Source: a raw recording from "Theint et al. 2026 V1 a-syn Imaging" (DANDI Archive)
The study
Lewy body dementias involve alpha-synuclein aggregates in cortical neurons and impaired visual perception. Thy1-jRGECO1a mice received alpha-synuclein pre-formed fibrils, which seed aggregates, or a control solution in primary visual cortex (V1), and were imaged awake through a cranial window over the following months, during spontaneous activity and visual stimulation.

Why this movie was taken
It is one of many recordings, not chosen for its content, and may be uneventful. It shows upper-layer V1 of an awake, head-fixed mouse 3 months after injection; the file does not say which injection. Left: two-photon fluorescence of jRGECO1a, a red calcium indicator that brightens when neurons fire; it does not report aggregates. Right: dF/F of the same field against each pixel's 30th percentile, black 0% to white +60%; faint flickering grain is photon noise. By protocol, gratings in one of 8 directions drift for 1 s, with 3 s of gray between; onsets and directions are not in the file. The clip is a 59.6 s excerpt, 150 frames, each averaging 4 raw frames taken at 10 Hz (0.4 s per frame). Pixels are 1.1 µm. Frames were rigidly aligned; motion in depth remains and no bleaching correction is stated.

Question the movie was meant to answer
What activity, if any, do neurons and their processes in this field show while gratings are presented, and where and when?

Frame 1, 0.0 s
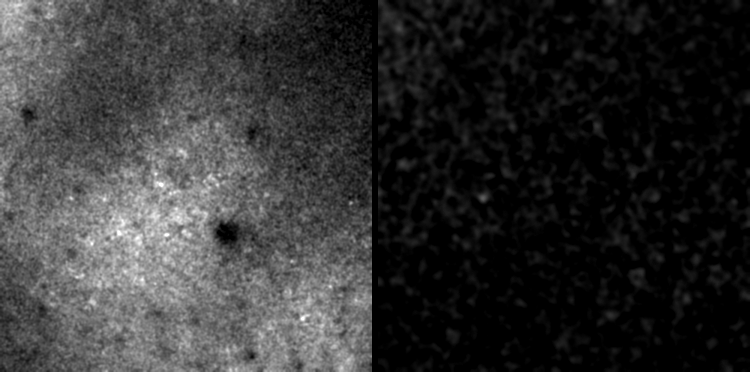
This is upper-layer visual cortex in an awake mouse, where Thy1-driven jRGECO1a fills pyramidal neurons and their processes. Drifting gratings reach V1 through retina and thalamus. Pyramidal cells tuned to the direction shown fire, calcium enters through voltage-gated channels, and the indicator brightens, then fades quickly as calcium is cleared: in anaesthetised V1 of Thy1-jRGECO1a lines the signal halves in about 0.11 to 0.18 s (PMC6181368). A brief burst could therefore fill a single 0.4 s frame. Local inhibition normally keeps such responses sparse. The study asks whether seeded alpha-synuclein aggregates alter this activity; here the injection is unknown and aggregates cannot be seen.

Most of the baseline fluorescence is a diffuse haze, probably densely intermingled dendrites and axons, with few clearly outlined cell bodies. The largest dark gap, about 30 µm wide, is probably a blood vessel passing through the plane; the smaller ones could be capillaries or unlabelled somata. The bright specks could be processes seen end-on, or the lysosomal indicator deposits known for jRGECO1a (PMC4846379). Brightness at rest reflects expression and optical access as well as calcium, so the dim upper region need not be less active.

The network is quiet now: dF/F is near zero throughout, and the faint soma-sized patches in the close-up barely exceed photon noise. This suits a gray interval, but a grating that drives few of these cells would look similar.

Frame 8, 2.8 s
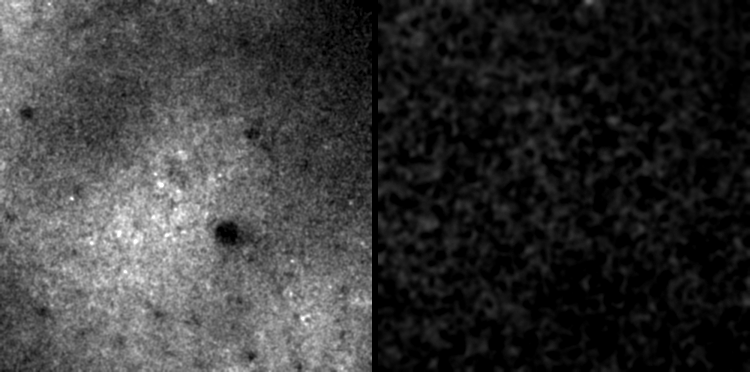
The network shows weak neuropil activity and the first brief single-cell flares. Fluorescence rises across the field at 0.4 s, dips at 0.8 s, peaks again at 1.2 s, then declines through 2.4 s and is back near zero now. Shared calcium entry into many intermingled dendrites and axons could do this, since neuropil sums the activity of many cells. Some movement in depth is possible in an awake animal, but specks and dark gaps stay in place, and small changes in their clarity are within photon noise. One cycle is too short to relate this to gratings.

Two compact spots stand out clearly from their surroundings. A ring-like soma in the upper left corner brightens at 2.0 s and is gone at 2.4 s, and a spot well above the vessel flares at 2.4 s, is weaker at 2.8 s. Short spike bursts with fast calcium clearance would give such one- to two-frame signals. A soma-sized patch near the right edge, well beyond the vessel, is only weakly raised from 0.4 to 1.2 s, and a lower-left patch at 2.0 to 2.4 s is weaker still.

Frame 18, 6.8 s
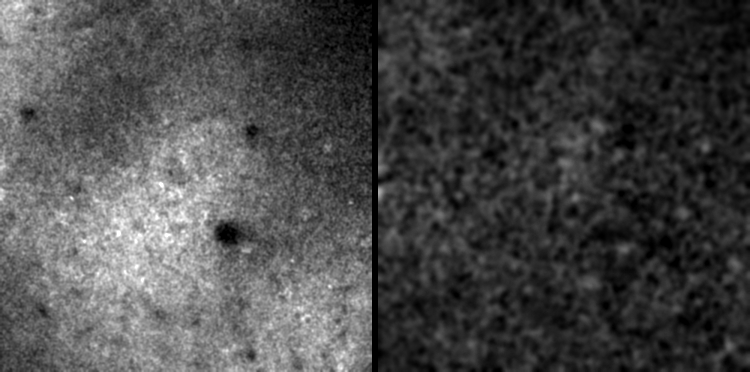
Two cells are good candidates for real firing, while the neuropil swings modestly. At 4.8 s a soma-sized patch left of centre is brightest, standing out in raw fluorescence too; it is weaker at 5.2 s and gone by 5.6 s. Near the right edge, another patch rises at the same time, stays raised through 5.6 s and is gone at 6.0 s. Nearby specks look much as they did at 4.0 s, so bursts of spikes and calcium entry, outlasting one frame in the second cell, are more likely than cells moving into the plane.

The neuropil brightens slightly at 3.6 s, most at 4.8 s and again at 6.8 s, with dips at 4.0 and 5.6 to 6.0 s. Shared visual input or arousal could drive such field-wide swings; in V1 of other mice, neuropil responds to moving gratings more reliably than single somata do (PMC5519560). Less than two stimulus cycles have passed, too few to judge any 4 s rhythm. Several weak patches at 6.8 s, including one beside the vessel, barely exceed noise.

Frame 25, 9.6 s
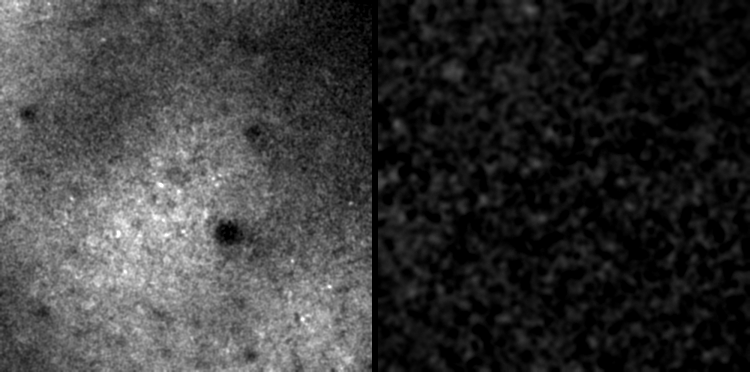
The neuropil brightens at 8.0 s more strongly than in earlier notes, after a low at 7.2 and 7.6 s, holds at a lower level through 9.2 s and nears baseline at 9.6 s. A shared burst of input to the intermingled dendrites and axons, from a grating or from arousal, would raise it field-wide within one frame and then sustain it. The same specks and gaps remain in view across the rise, so depth motion is not needed to explain it, although a small shift cannot be excluded. Two cycles are too few to test a 4 s rhythm.

Two cells flare briefly. The patch near the right edge that was active around 4.8 s brightens again at 8.8 s and is nearly gone at 9.2 s, and a repeat in the same place favours one neuron firing again. A soma-sized spot at the lower left flashes at 9.2 s, clearly in the raw fluorescence too, and falls to a faint trace at 9.6 s. Such quick loss suits the fast clearance reported for Thy1-jRGECO1a mice, so a brief spike burst is the likelier reading.

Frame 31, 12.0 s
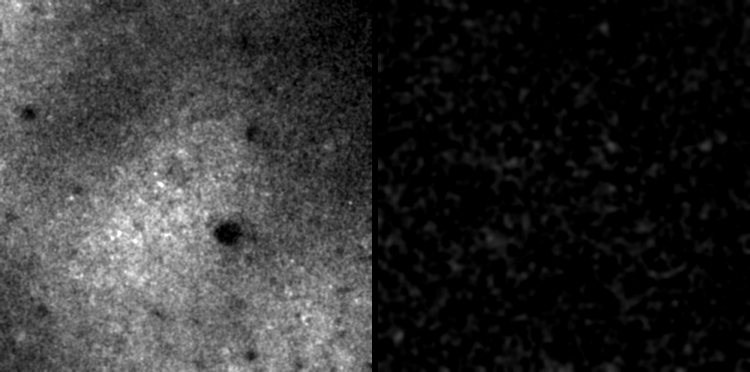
The neuropil brightens almost everywhere at 11.2 s, close to the rise at 8.0 s in size, straight after a field-wide low at 10.8 s. It is about half as strong by 11.6 s and near baseline at 12.0 s. Fast onset and stepwise fading are compatible with a burst of shared calcium entry into dendrites and axons, with jRGECO1a dimming as calcium is cleared. The vessel lumen and smaller dark gaps brighten far less than the tissue around them, which argues against stray light added evenly. Specks and gaps keep their arrangement through the dip and the rise, so a movement in depth, though possible with the animal's own motion, has no clear support. The rise comes 3.2 s after the one at 8.0 s; single intervals between peaks are a poor test of a 4 s cycle, and only three cycles have passed.

A compact, soma-sized spot beyond the vessel is weakly visible at 11.2 s, bright at 11.6 s as the neuropil fades, and gone at 12.0 s. A neuron firing a few spikes is plausible, since jRGECO1a in these mice can fade within a frame.

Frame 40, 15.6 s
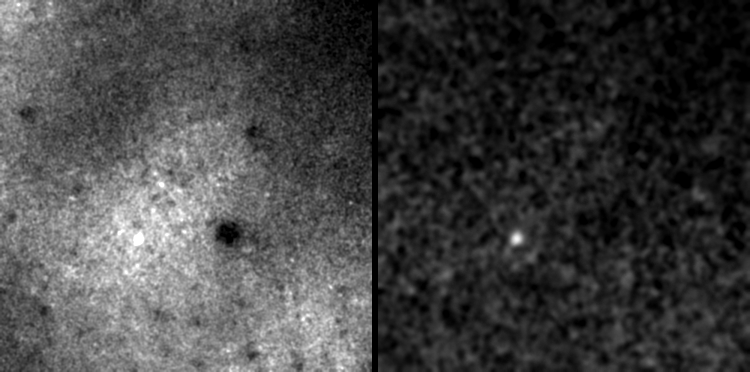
One neuron is now probably firing strongly, the clearest single-cell event so far. A compact, soma-sized spot about 100 µm to the left of the large vessel is absent at 14.4 s, bright by 15.2 s and still bright at 15.6 s. Its dF/F approaches the top of the scale while the surrounding neuropil rises only weakly. A burst of spikes driving calcium in faster than it is cleared would explain this, and because the indicator fades quickly in these mice, two bright frames imply firing that continued for several tenths of a second. The spot keeps its place and brightness, and a small dark gap just above it keeps its outline, so a passing focus shift is less likely, though not excluded. The cell could be tuned to the grating on screen or firing spontaneously; one event cannot tell.

The neuropil rises modestly at 12.8 to 13.2 s, is near baseline at 13.6 and 14.4 s, then rises again alongside the cell, possibly from shared input. A weaker lower-left patch at 13.2 s is gone by 13.6 s and remains uncertain.

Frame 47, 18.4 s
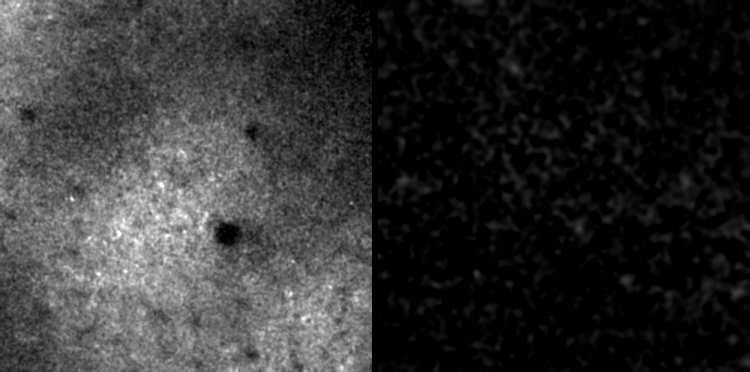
The strongly active neuron stops firing and its signal clears in steps: the spot left of the vessel is plainly dimmer but still visible in place at 16.0 s, in raw fluorescence as well, and gone by 16.4 s. This fading tail, with the gap beside the cell unchanged, supports spike-driven calcium rather than a soma sliding out of the plane.

Other cells follow. A compact spot in the upper left brightens at 16.8 s, is as bright at 17.2 s and weaker at 17.6 s, and one at the right edge peaks at 17.2 s and fades more gradually. At 18.0 s several soma-sized spots flare together, most clearly one near the lower border beyond the vessel, with others beyond and above it. Nearly all drop sharply by 18.4 s, as brief bursts would with the fast decay reported for these mice.

The neuropil is low at 16.0 to 16.4 s, rises from 16.8 s to a peak at 18.0 s and is near baseline by 18.4 s. A shared input driving several cells and their surrounding processes could do this. Its timing cannot yet be tied to gratings.

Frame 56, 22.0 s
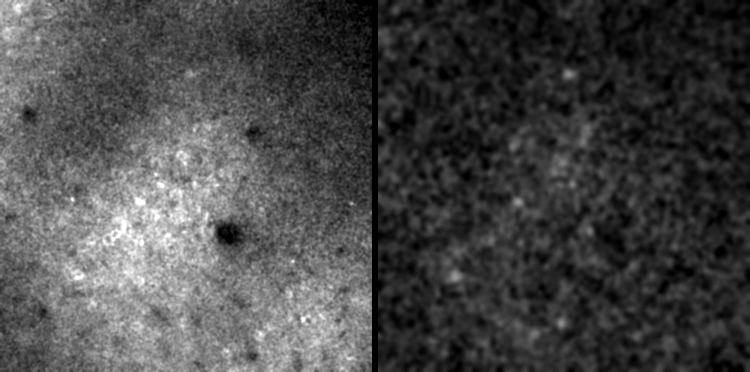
A neuron near the left edge fires, and the neuropil then swings twice more. Its compact spot, level with the vessel, appears at 20.4 s in dF/F and raw fluorescence, is dimmer in place at 20.8 s and weak by 21.2 s. A spike burst cleared over about a second, or a few bursts in succession, would explain this, since the neuropil is still only modestly raised at 20.4 s.

The neuropil is almost silent at 19.2 s, brightens by 20.8 s, falls to near zero at 21.6 s, then brightens almost everywhere within one frame at 22.0 s. Shared input that makes several pyramidal cells fire while calcium enters the surrounding processes could do this. At 22.0 s several spots flare for one frame, and a ring-like outline at the lower left, probably a soma with indicator excluded from the nucleus, coincides with one of them. Firing would brighten such a ring; bringing it into the focal plane would too, but the wider pattern of specks and gaps is unchanged.

Different spots at 20.4 and 22.0 s therefore more likely mean that different cells fired. A grating link remains open after five cycles.

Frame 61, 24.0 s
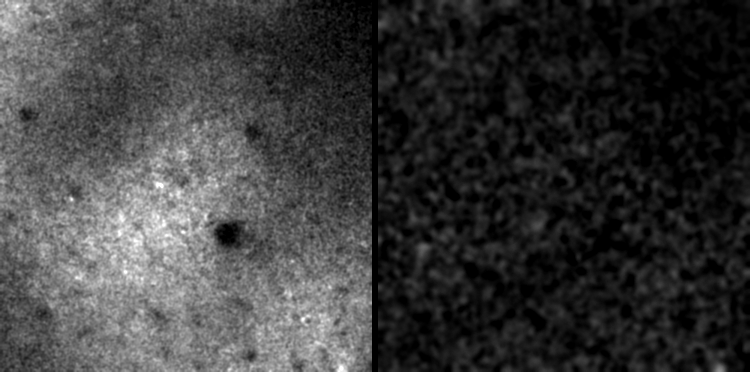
Two neurons give convincing signs of firing. At the lower-right edge of the field a soma-sized spot, absent at 22.8 s, is bright in both dF/F and raw fluorescence at 23.2 and 23.6 s, and dimmer but still present at 24.0 s, when the neuropil is back near baseline. It also showed at 18.0 and 20.4 s, so one cell probably fires repeatedly. Near the left edge, the neuron active at 20.4 s flares again in the same place, to the top of the scale at 23.6 s, and leaves only a faint remnant at 24.0 s. A return to the same spot about 3 s later makes a stray process crossing the plane unlikely. Spike-driven calcium entry followed by clearance fits both.

The neuropil drops below its baseline almost everywhere at 22.4 s, then rises broadly to its highest level so far at 23.2 s and fades stepwise through 24.0 s, perhaps from shared input. Because baseline is each pixel's 30th percentile, falling below it is expected in quiet moments, and specks and gaps do not change, so depth motion is not required. Whether gratings set the timing remains uncertain.

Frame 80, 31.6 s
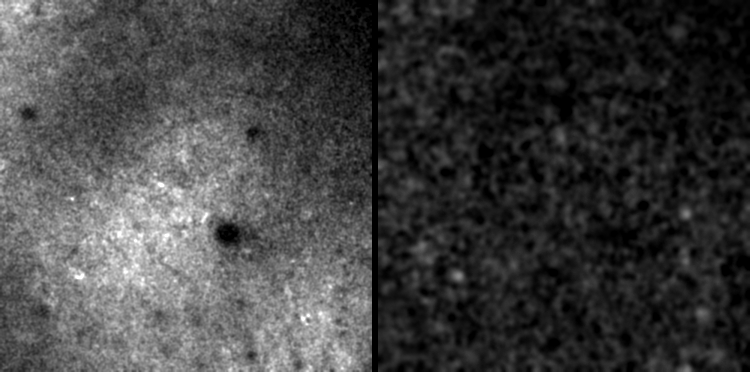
The network goes through its longest quiet stretch so far, then a lower-left neuron fires again. Neuropil signal is weak at 25.2 s, below baseline almost everywhere at 26.4 s and still low at 28.0 s. Less shared input to dendrites and axons would do this; bleaching does not explain it, since fluorescence recovers by 29.2 s. Single cells are not silent: a spot below the vessel flares at 24.4 s, and the lower-right edge spot, gone by 25.2 s, returns at 27.2 s.

At 29.2 s a compact, soma-sized spot flares at the lower left, above the top of the scale and obvious in the raw fluorescence, in the place that flashed at 9.2 s. At 29.6 s it is less than half as bright while the neuropil around it rises further, and it is nearly gone by 30.0 s. That opposite trend is what spikes followed by calcium clearance would give.

By 31.6 s the neuropil is up again, with a ring-like soma about 30 µm from that spot and the cell beyond the vessel last seen at 11.6 s. Neuropil lows near 18.4, 22.4, 26.4 and 30.4 s fall 4 s apart, a first hint of the stimulus cycle.

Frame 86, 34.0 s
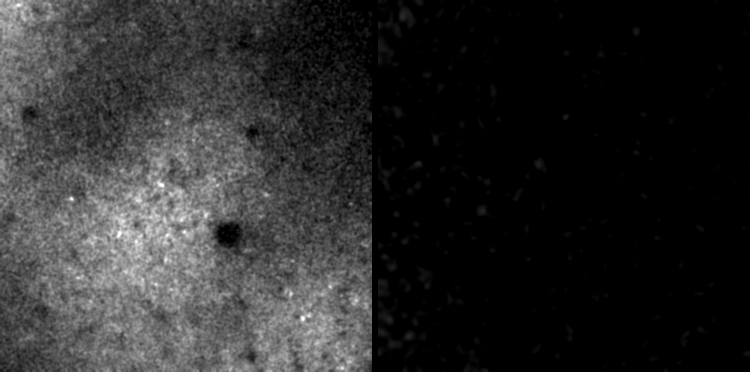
The left-edge neuron fires for the third time, then the neuropil signal falls away. At 32.4 s its compact spot flares above the top of the dF/F scale and is clear in raw fluorescence, in the place that lit up at 20.4 and 23.6 s, while the neuropil rises only modestly. It is gone at 32.8 s; with the half-decay of 0.11 to 0.18 s reported for Thy1-jRGECO1a mice (PMC6181368), a short burst should fade that fast. A spot at the upper right appears in the same frame and declines over the next few, and the right-edge cell seen at 8.8 s flares at 32.8 s.

An elongated structure beside the vessel, probably a dendrite or other process, brightens at 33.2 s and weakens over the next two frames. Calcium entry fits this graded fade, although it was faintly visible in raw fluorescence at 31.6 s, so a small movement could contribute.

The neuropil is modestly raised at 33.6 s, then below baseline almost everywhere at 34.0 s. Specks stay sharp and in place as the haze dims, as expected if calcium in the processes falls rather than the plane shifting. This low comes about 4 s after the one at 30.4 s.

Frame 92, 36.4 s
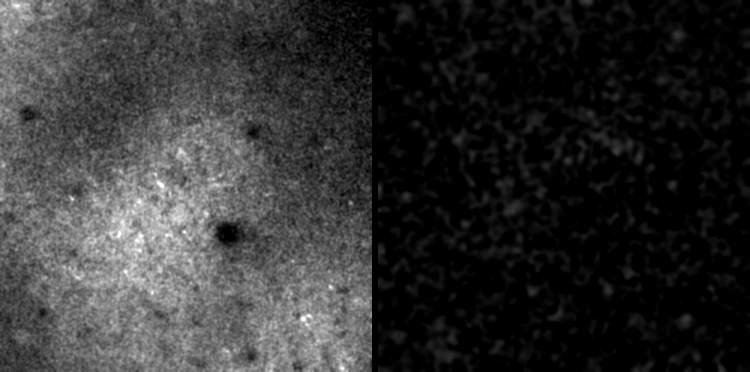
The neuropil makes a full calcium-like swing: it stays below baseline through 34.8 s, rises almost everywhere at 35.2 s, peaks at 35.6 s, then weakens stepwise to slightly above baseline at 36.4 s. A shared burst of input driving calcium into dendrites and axons, then waning, fits this rise and fall. Specks and dark gaps keep their arrangement, so depth motion has no clear part in it. The low at 34.0 to 34.8 s and the rise after it follow the low near 30.4 s and rise at 31.2 s by about 4 s, and field lows have now spaced themselves this way for several cycles, as a response to regularly presented gratings would.

Near the left edge, level with the vessel, the neuron seen at 20.4, 23.6 and 32.4 s flares again at 35.6 s in both dF/F and raw fluorescence, is dimmer in the same place at 36.0 s and gone by 36.4 s. A fourth return makes this the most reliably active cell so far. It fires here as the neuropil peaks, but at 32.4 s the neuropil was only modestly raised, so the cell is not simply following the field. A spot near two ring-like somata at 35.2 s lasts one frame and remains uncertain.

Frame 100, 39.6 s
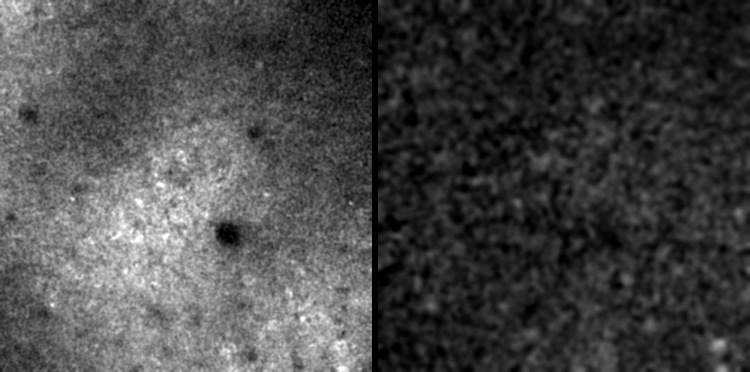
The strongly active neuron left of the vessel fires a second time, while the neuropil goes through another full swing. Its soma-sized spot, last bright at 15.2 to 15.6 s, reappears in the same place at 38.8 s in dF/F and raw fluorescence and is much weaker at 39.2 s. The return shows that the earlier flare belonged to a lasting soma. Below the vessel, a ring-like soma brightens at 38.8 s, holds at 39.2 s and dims at 39.6 s while the neuropil around it brightens; that opposite trend suits spikes being cleared. It too had flared before, at 24.4 s. At 39.6 s a spot near the lower-right corner coincides with a ring-like outline, probably another firing soma. Earlier, the upper-left cell of 16.8 s flares again at 36.8 s.

The neuropil rises broadly by 37.6 s, falls below baseline almost everywhere within one frame at 38.0 s, is still low at 38.4 s, and is up again at 39.2 and 39.6 s. Specks and gaps stay in place through the drop, so less shared input, read out by a fast indicator, is enough to explain it. Lows near 30.4, 34.4 and 38.0 to 38.4 s are again about 4 s apart, supporting a link to the stimulus cycle.

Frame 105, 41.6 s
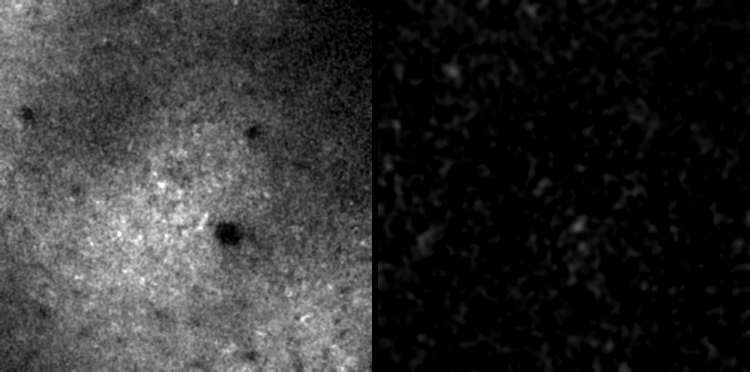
A process beside the vessel and the lower-left neuron both brighten at 41.2 s. The process, just up and left of the vessel, is absent from dF/F at 40.8 s, flares at 41.2 s in both dF/F and raw fluorescence, and leaves a weaker remnant at 41.6 s while the neuropil around it is below baseline. The same elongated structure brightened and faded at 33.2 s, so spike-driven calcium entry into one dendrite is plausible; because the remnant lies slightly off the flare's position, a small slide through the plane could add to it. In the same frame the lower-left soma that fired at 9.2 and 29.2 s flares more weakly, and it is back to its resting level at 41.6 s.

The neuropil falls below baseline by 40.0 s, recovers modestly at 40.8 to 41.2 s, and falls again at 41.6 s. The lower-right corner spot from 39.6 s goes with the first drop, as a short burst would in these mice. Drops of one frame are within reach of the indicator's fast decay, and specks and gaps show no matching change. The low beginning at 41.6 s arrives about 4 s after the one at 38.0 s.

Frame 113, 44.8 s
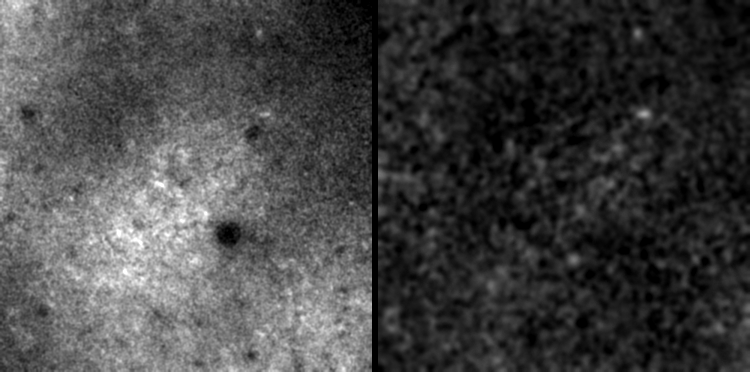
A neuron beyond the vessel, about 90 µm away, gives one of the best-supported signs of firing. Its compact spot appears at 42.8 s, peaks at 43.2 s in both dF/F and raw fluorescence, is dimmer in the same place at 43.6 s, and is nearly gone at 44.0 s. It lit up in this place at 11.6 and 31.6 s too, which makes a process drifting through focus unlikely. With the fast indicator decay of these mice, a response this long means continued firing for about a second.

The neuropil, below baseline almost everywhere at 42.0 s, recovers broadly by 42.8 s. At 43.2 to 43.6 s it brightens most above and beyond the vessel. A regional rise points toward local input to dendrites and axons, although uneven focus could contribute.

From 44.4 s an elongated spot beside the small gap above the vessel brightens, and by 44.8 s it is joined by a compact spot in the dim upper right; both are probably active cells or processes. Neuropil rises near 35.2, 39.2 and 43.2 s, and lows near 34.4, 38.4 and 42.0 s, keep a 4 s spacing despite smaller swings between them, so a link to the gratings is now likely, though their onsets are unknown.

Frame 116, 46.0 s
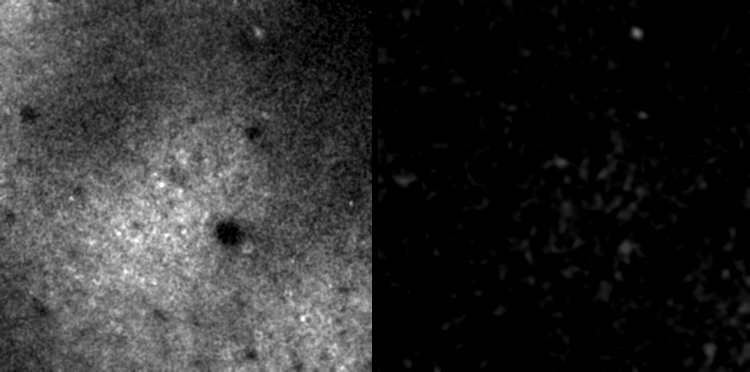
Two cells or processes stay active for longer than most. The elongated structure beside the small gap above the vessel remains bright at 45.2 and 45.6 s and still stands out from its surroundings at 46.0 s, after the neuropil has fallen. In the upper right, a compact spot already lit at 44.8 s persists and becomes brightest at 46.0 s, just as the neuropil drops below baseline. Because the indicator halves within 0.2 s in these mice, signals lasting several frames imply continued firing, and their survival through the drop shows that local activity is not simply following the field. A depth shift favouring these structures is possible, but specks and gaps elsewhere do not change with it.

Near the left edge, higher than the vessel, a weaker spot appears at 45.2 s, brightens at 45.6 s while the surrounding neuropil fades, and leaves a faint crescent at 46.0 s. A brief burst fits, although it is hard to see in raw fluorescence.

The neuropil rises broadly at 45.2 s to nearly its highest level, weakens at 45.6 s, then falls below baseline at 46.0 s, about 4 s after the low at 42.0 s.

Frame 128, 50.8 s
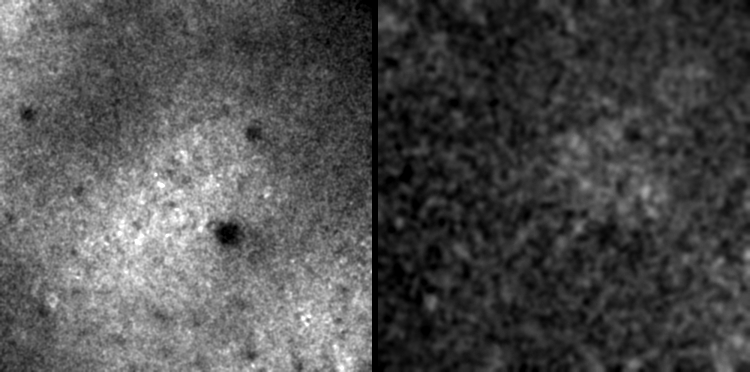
The neuropil stays quiet for about 4 s, but single neurons keep firing. The upper-right spot fades step by step from 46.4 to 48.0 s, the longest decline of any cell here, probably firing that tapers off. A ring-like soma in the upper left corner flares at 47.6 s where one did at 2.0 s, and a spot at the top border stays lit from 47.6 to 48.4 s. At 49.6 s the lower-left neuron of 9.2, 29.2 and 41.2 s flares again, and at 50.4 s so does the left-edge neuron of 20.4 to 35.6 s. Both are single-frame events against a dark neuropil, so these cells do not need a field-wide rise to become active.

The neuropil remains near or below baseline from 46.4 to 50.4 s, with only a slight rise at 47.6 s, so the rise expected from the 4 s spacing is weak or missing in this cycle. A visual response can vary with direction or arousal. At 50.8 s fluorescence is raised almost everywhere, most above and beyond the vessel, as a shared input reaching dendrites and axons in that region would do; the small gap above the vessel stays darker than the tissue around it.

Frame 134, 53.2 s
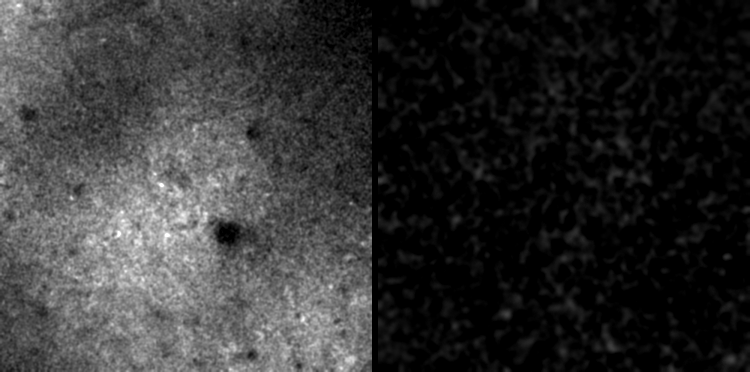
A neuron near the lower-right corner gives the strongest single-cell sign of firing in this movie. It is weak at 51.6 s, flares at 52.0 s above the top of the dF/F scale and clearly in raw fluorescence, stands out from its surroundings just as strongly at 52.4 s, and is nearly gone at 52.8 s. A spot flared in the same place at 39.6 s, and a neighbouring ring-like soma stays visible through 52.4 s without matching dF/F. A sustained spike burst followed by calcium clearance therefore fits much better than a cell sliding into focus, and the quick fade suits jRGECO1a in these mice. At 52.8 s a separate spot lights up about 20 µm away and fades by 53.6 s earlier levels only partly by 53.2 s, probably a neighbour, while the right-edge cell of 8.8 and 32.8 s flares and begins to fade.

The neuropil falls at 51.2 s except above and beyond the vessel, returns by 51.6 to 52.0 s, then weakens stepwise to near baseline at 53.2 s. The region that held up through the drop points to local activity, since a field-wide change of light or focus would not spare it. The stepwise fall fits waning input. With onsets unknown, no response can be assigned to a particular grating.

